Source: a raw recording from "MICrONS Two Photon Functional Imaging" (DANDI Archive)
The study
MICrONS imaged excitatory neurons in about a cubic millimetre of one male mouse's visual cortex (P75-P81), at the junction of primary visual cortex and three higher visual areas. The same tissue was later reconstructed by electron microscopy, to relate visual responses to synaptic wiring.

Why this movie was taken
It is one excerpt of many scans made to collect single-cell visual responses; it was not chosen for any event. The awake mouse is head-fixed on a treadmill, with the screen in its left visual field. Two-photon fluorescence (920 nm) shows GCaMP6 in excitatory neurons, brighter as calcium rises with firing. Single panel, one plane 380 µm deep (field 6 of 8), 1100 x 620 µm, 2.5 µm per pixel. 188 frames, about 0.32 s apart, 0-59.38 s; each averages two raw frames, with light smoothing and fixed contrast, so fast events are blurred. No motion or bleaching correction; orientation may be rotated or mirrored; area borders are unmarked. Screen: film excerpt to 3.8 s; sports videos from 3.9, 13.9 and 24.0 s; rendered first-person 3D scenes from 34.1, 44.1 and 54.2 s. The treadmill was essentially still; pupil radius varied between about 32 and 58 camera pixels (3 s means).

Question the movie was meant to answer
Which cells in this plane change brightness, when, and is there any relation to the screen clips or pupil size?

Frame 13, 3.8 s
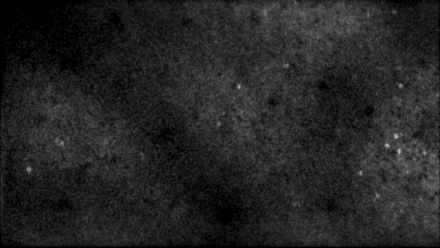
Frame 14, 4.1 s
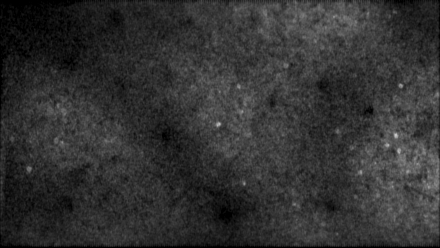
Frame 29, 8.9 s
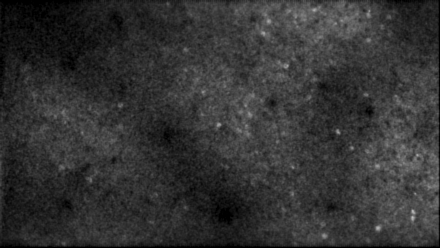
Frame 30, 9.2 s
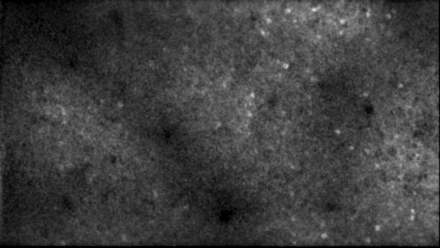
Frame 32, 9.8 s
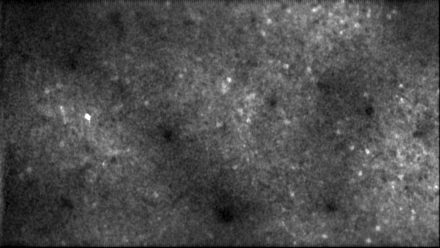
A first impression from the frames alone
Only the two switches that change clip category are followed by plane-wide recruitment. Seen: neuropil jumps after 3.9 s, and neuropil plus many somata rise after 34.1 s. The other four switches bring no comparable plane-wide step. From the background: 3.9 s is film to sports and 34.1 s is sports to rendered 3D, while the other four stay within one category (sports to sports, or rendered to rendered). My earlier notes did not use this grouping. Baseline state alone does not explain it, because activity is also fairly low and the pupil fairly wide at 54.2 s, where only a brief bump follows. Inference: cortex may respond to a change in scene statistics to which it had adapted, a deviance-like signal, or simply to a larger luminance or contrast step. If all six switches were interchangeable, picking exactly these two would be a 1 in 15 outcome, and I found the pattern afterwards. High activity at 13.9 and 44.1 s may also hide a step.

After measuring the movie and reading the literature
Changing video type often reshuffles active cells
In one mouse, 9 of 17 switches to a different kind of video were followed by an unusually large change in which visual-cortex spots were bright, against 3 of 16 switches within the same kind; the cause is untested and may simply be that same-kind clips look more alike.

The deciding test could not be run. Without stimulus frames or gaze, we cannot separate a response to a change of video type from a response to a larger image change, or tell whether same-type clips continue one another.

The first reader saw plane-wide brightening after only two of six switches, the two that change video type. The brightening is there in the main movie: about a quarter of baseline after 3.9 and 34.1 s, with no comparable raw rise at the other four. It is not plane motion, and it scales with tissue brightness rather than adding uniform light. But it is less special than it looked. Raw, both steps rank near the 85th percentile of ordinary moments, and the movie's two largest rises follow no switch. Recruitment is the wrong word: the share of cells rising was ordinary at both switches. At 34.1 s the set of bright cells changed more than at any non-switch moment; at 3.9 s it did not.

Across six movies of the same mouse there are 33 usable switches. Brightness rises after 11 of 17 type changes and 9 of 16 same-type switches, and the raw step difference fails without the main movie (p=0.23). Turnover of the bright set does better. It exceeds the 90th percentile of ordinary moments after 9 of 17 type changes and 3 of 16 same-type switches; without the main movie, 8 of 15 and 3 of 12, which as counts is not significant (p=0.14). Its mean, tested by shifting the switch times, is above chance after type changes (p=0.0002), at chance otherwise (p=0.60), and differs without the main movie (p=0.0034), without any other single movie, and after adjustment for brightness.

The evidence is uneven. One movie runs the other way and two are inconclusive alone. The contrast is clean into rendered 3D scenes (6 of 7 against 0 of 5 above local median) but unresolved for sports and film. The least cell-like spots show a weaker version, so somatic origin is not established. No lasting type-specific pattern was found.

My reading, an inference, is ordinary tuning: bigger image changes replace more of the active set, while slow state and baseline decide whether mean brightness shows it. Continuous or look-alike rendered clips are a serious possibility. A deviance signal is neither shown nor excluded.

The source Methods give no general clip order or luminance matching, and no switch analysis was found in the passages read. The nearest paper opened reports stronger V1 responses to unexpected gratings. What remains is a descriptive contrast in one mouse, worth repeating across all scans with the stimulus frames.

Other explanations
1. Adaptation to type with a deviance-like response. For: between-type mean only. Against: no clear net rise in replication (rises 9/15 vs 7/12; cells rising p=0.13, without main 0.10). Needs stimulus-matched test, not runnable. About 10%.
2. Same-type neighbours are one continuous source (counted inside the best explanation, about 35%). For: 0 of 5 rendered-to-rendered switches exceed the local median. Against: 2 of 16 within-type switches pass the 95th percentile; same-type neighbours are 13 of 28 natural switches, not clearly above one third (p=0.10); the paper does not give order.
3. Baseline state alone. As account of the main movie's raw brightness pattern about 35%: raw percentiles are ordinary and larger rises have no switch. As account of turnover below 3%: adjustment for brightness, step and variance leaves it.
4. Motion, screen light or processing artefact. Motion checked in main only. Light contamination disfavoured by scaling with brightness. Below 4%.
5. Eye movement or pupil reflex at switches. Not testable. About 8%.

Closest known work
Nearest opened: PMC9981605 (passages). Same: two-photon V1, stronger response to a change against a predictable recent past. Differs: controlled gratings against matched random sequences. Left as new: only a descriptive contrast of natural clip-type switches in one mouse.
PMC11981939 (opened): source of data; no switch analysis found.
PMC8397750 (opened, passages): episodic single-cell V1 responses to one 30 s film with no cuts.
PMC11981947 (opened, passages): same stimulus set, signal correlations over 10 s clips.
PMC11981942 (opened, passages): model generalisation across stimulus types.
PMC12975128 (opened, passages): movie reconstruction, clip by clip.
PMC11933010 (opened; search words not found): superior colliculus natural movies.
Abstract only: PMC13648692 (mismatch changes population pattern while mean changes largely cancel; closest in form), PMC11787536 (unexpected omissions), PMC5001718 (human fMRI, scene transitions), PMC12803279 (global/local oddball V1).

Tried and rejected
Went against or gave nothing: raw brightness step without main p=0.23; fraction of cells rising p=0.13; lasting type-specific pattern, non-adjacent same vs different type difference 0.026, p=0.17, adjacent -0.053 vs -0.045; direct percentile contrast without main p=0.014-0.12 over five window settings; count contrast without main p=0.14 and 0.19; non-cell control spots also positive; other5 reversed, other3 and other6 not significant alone; sports and film not resolved. Clip runs p=0.10.
Rejected: motion in main and uniform screen light; low-signal explanation of turnover (adjusted).
Could not run: stimulus regression, gaze, clip continuity, a second mouse.
Processing: two- or three-frame averaging, smoothing and my five-frame windows blur timing and could not by themselves align turnover to type changes only; but 8-bit fixed contrast, missing motion correction in the other movies, and the choice of one excerpt per scan limit it. All switches in these excerpts were counted except two too near the end (other3 59.1 s, other4 59.0 s). Tests were chosen after seeing the data and not corrected for number.

